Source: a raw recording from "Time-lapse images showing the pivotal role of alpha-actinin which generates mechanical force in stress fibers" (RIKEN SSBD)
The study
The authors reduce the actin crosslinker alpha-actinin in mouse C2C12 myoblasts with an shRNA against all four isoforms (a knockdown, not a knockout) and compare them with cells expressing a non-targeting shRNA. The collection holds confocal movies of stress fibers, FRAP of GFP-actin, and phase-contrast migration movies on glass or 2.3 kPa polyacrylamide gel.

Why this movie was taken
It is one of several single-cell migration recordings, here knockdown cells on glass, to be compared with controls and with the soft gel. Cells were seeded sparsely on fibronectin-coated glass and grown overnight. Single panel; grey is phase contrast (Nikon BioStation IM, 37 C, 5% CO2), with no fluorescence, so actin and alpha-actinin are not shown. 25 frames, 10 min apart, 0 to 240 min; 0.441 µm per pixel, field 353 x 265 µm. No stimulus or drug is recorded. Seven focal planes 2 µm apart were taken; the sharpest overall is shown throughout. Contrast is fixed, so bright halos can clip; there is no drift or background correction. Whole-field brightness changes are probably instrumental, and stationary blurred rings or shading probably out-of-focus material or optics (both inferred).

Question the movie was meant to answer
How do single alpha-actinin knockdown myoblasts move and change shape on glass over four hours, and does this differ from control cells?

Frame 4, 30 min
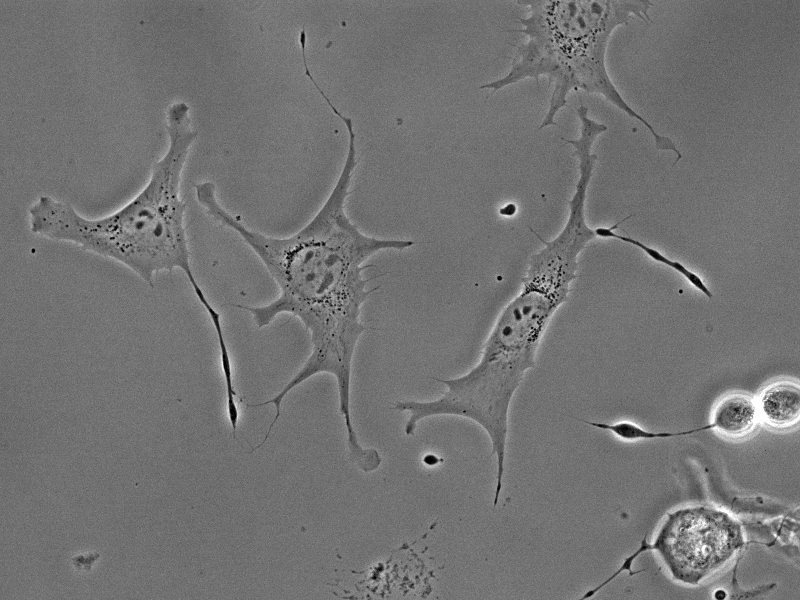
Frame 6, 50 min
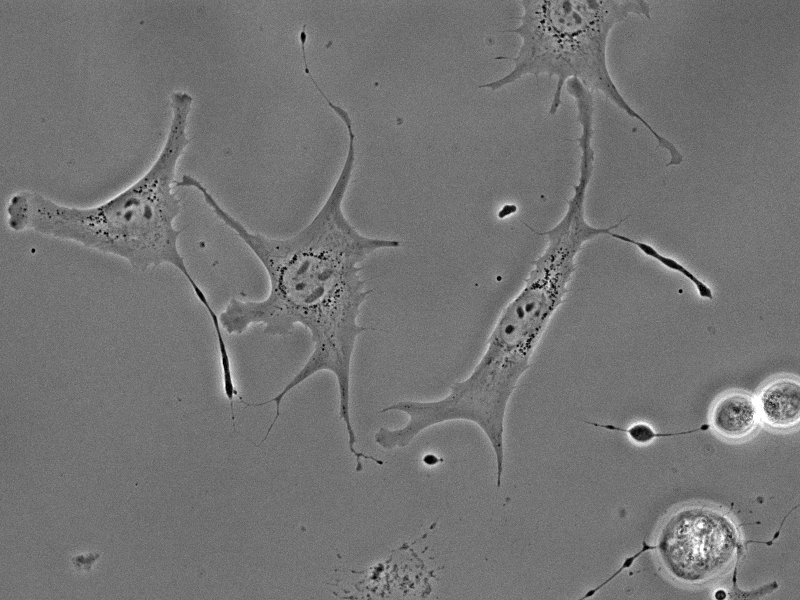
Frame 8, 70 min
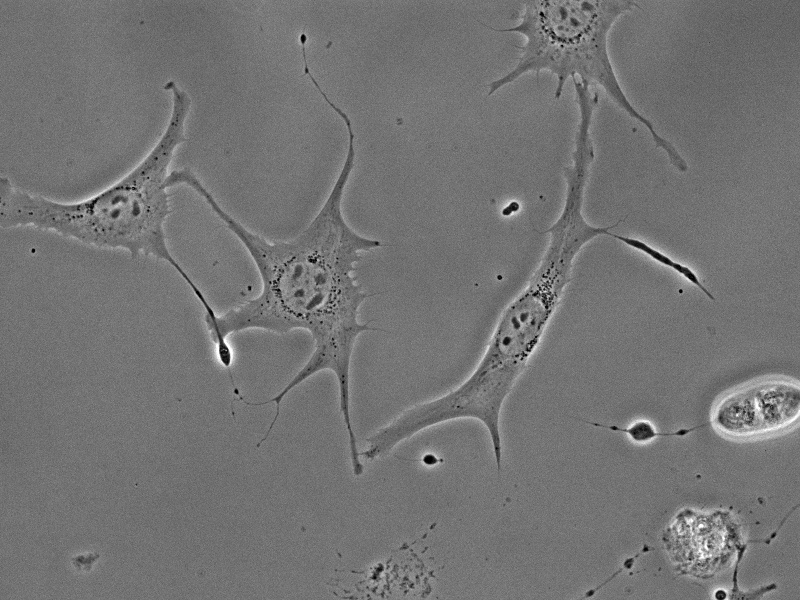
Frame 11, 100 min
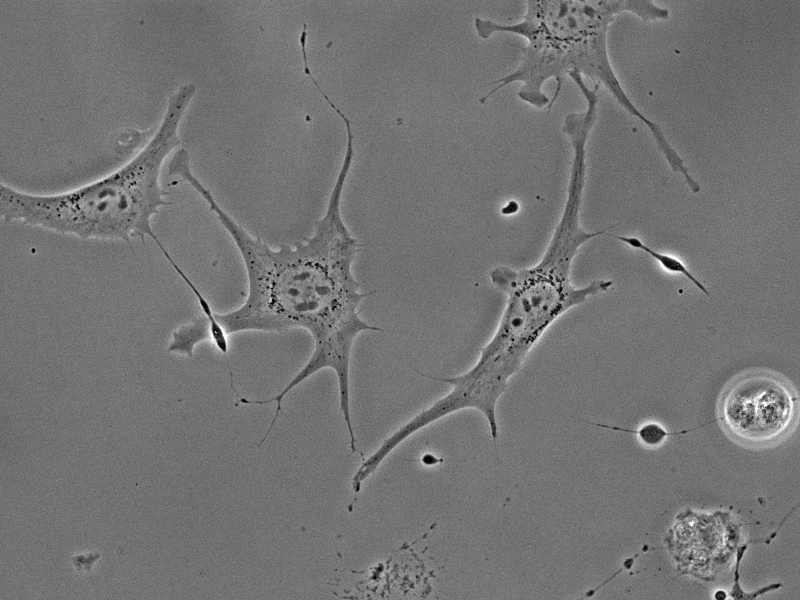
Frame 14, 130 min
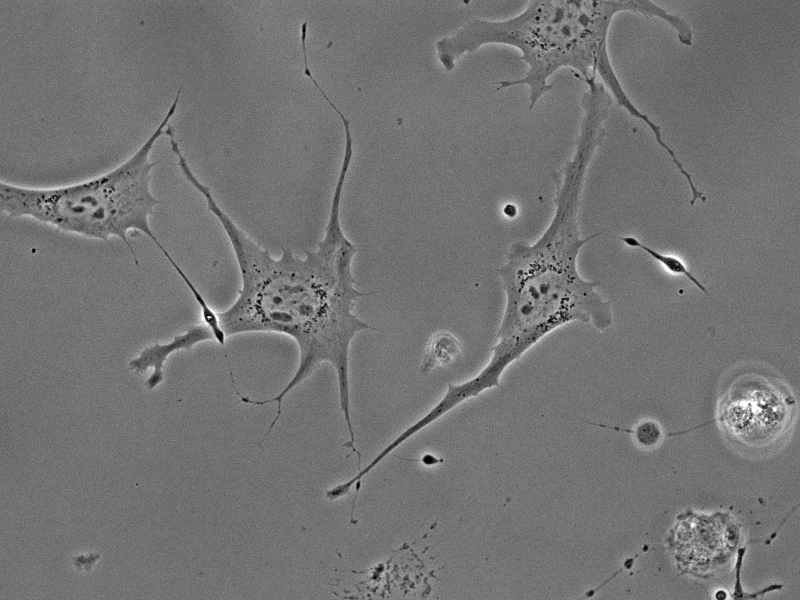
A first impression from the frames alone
Two rounded bodies come within one smooth outline in under 10 min, then compact into a near-sphere. Seen: a clear notch separates the bodies at 60 min. At 70 min one oval halo encloses two granular masses with a bright zone between them, and by 90 min the outline is almost round. Established: late furrow regression can reunite daughters and leave a binucleate cell. Inference: a failed abscission fits, and alpha-actinin has been linked to furrow actin, but no division was seen here, and tight adhesion of two cells would look similar. The merge precedes the pair's later blebbing, so it may also be an early step in dying.

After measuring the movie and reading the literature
Two touching round cells merge into one outline
In muscle precursor cells with reduced alpha-actinin, two touching round cells came within one smooth outline in under ten minutes, and in another movie the only pair of daughters whose division was filmed came together again after about 80 minutes, which fits but does not prove a failed last step of division.

Dividing cells stay joined by a thin bridge until it is cut; if cutting fails, the daughters can flow back into one cell with two nuclei. The first reader asked whether a rounded pair does this.

What could not be tested comes first. No membrane, chromatin or midbody is labelled, the main pair's division was not filmed, and no control division was seen. Neither sisterhood of this pair nor a knockdown effect can be decided.

The event is real, once in this movie. The waist goes from 0.78 of body width at 60 min to 0.98 at 70 min, and the body then shortens and broadens. Drift is at most 0.25 px and brightness is steady. Each frame is a single focal plane, not a projection or average, and a plane change could alter halo brightness but would not move the outline or shorten the body. One plane cannot show whether a membrane still divides the two.

Evidence against full merging: a bright band and two granular masses persist. Evidence for it: the band stops short of the rim on one side, which an early bleb could mimic. Evidence for dying: both bodies were already swelling and dimming, their processes faded, a neighbour lost its halo in the same step, and blebs followed.

A second case is clearer. In knockdown movie 0203_12 one cell rounds and is two daughters by 120 min; they stay distinct to 190 min, join at 200 min and share one outline from 210 min. The bright gap falls from 255 to 143 and, after a residual peak at 210-220 min, is gone. There is no blebbing or halo loss. One daughter sliding over the other remains possible: the outline keeps a slight notch, although the area falls only about 8%. So 1 of 1 filmed divisions ended in reunion, in 1 of 3 other knockdown movies and 0 of 2 controls, mostly sampled at every third frame. A control cell has several nuclei, and fragments coalesce in a control, so neither multinucleation nor merging is special to knockdown.

The nearest paper opened, PMC4571092, already films daughters fusing after a prolonged bridge on soft gel. ACTN4 knockdown slows proliferation (PMC2978680), but depletion is cited as speeding division (PMC11467475). A link through weak traction (PMC11347286) is a guess. Scoring divisions in knockdown, control and rescue with labels would settle it.

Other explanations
1) Tight contact with both membranes intact: main pair about 27%. For: bright band and two masses persist. Against: band stops short of the rim on one side, but an overlying early bleb could look the same. For 0203_12 about 15%, including one daughter sliding over the other so that the gap is hidden in the image: for this, the waist is still 0.82 at 210-220 min and solidity (0.936 at 190 min, 0.947, 0.961, 0.924 at 200-220 min) does not rise cleanly; against it, outer area falls only about 8% from 190 to 210 min (6554 to 6005 px), where strong overlap should shrink it more.
2) Joining caused by dying: main pair about 25%. For: swelling, fading beaded processes, later blebs, neighbour collapsing in the same step, and coalescing fragments in control 0204_1, which show that small refractile bodies can merge without division or knockdown. Against: 0203_12 shows no blebbing or halo loss (halo 145-160 throughout), though its own later fate is not filmed.
3) Myoblast fusion: about 2%; no differentiation is recorded.
4) Drift, splice or whole-field focus artefact: below 1%.
Cause: failure without any knockdown effect is as compatible as a knockdown effect; a control cell with several nuclei is present in 0204_1.

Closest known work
Nearest, opened by keyword: PMC4571092. Dermal fibroblasts on soft gel furrow, form midbodies, stay linked and then the presumptive daughters fuse by time-lapse; about 23% fail. Same: late reunion after full furrowing. Differs: soft gel, no alpha-actinin change; its cells complete division on hard gel. Left as new: only the cell type and condition, in 1 filmed division.
PMC2978680 (opened by keyword): ACTN4 knockdown mouse lung fibroblasts proliferate more slowly with larger cells and nuclei, said to fit a role in cytokinesis. Differs: no filmed regression in the passages read.
PMC11467475 (opened by keyword): cites Mukhina et al. 2007 that alpha-actinin overexpression inhibits and depletion accelerates division, which speaks against simple furrow failure on depletion. Mukhina 2007 (PMC2093944) was tried and is not in the open collection.
PMC4891019 (not opened; abstract): cytokinesis regression after chrysotile.
PMC11347286 (opened by keyword): alpha-actinin depletion lowers traction in C2C12; no division result found.

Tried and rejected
Outer-halo mask: it includes the halo between bodies, so its neck column is uninformative; replaced by the straightened waist profile. In 0203_12 the waist value at 200 min (0.30) is distorted by the attached process, and band contrast against flanks stays locally positive (up to 67) at 210-220 min because of internal granules or a remnant; that event rests on the images and the junction profile. Volume conservation was not used: halo edges overstate radius and the frame cuts the right body. The coalescing bodies in control 0204_1 are small fragments and are not counted as a cell pair, but are counted as evidence for rival 2.

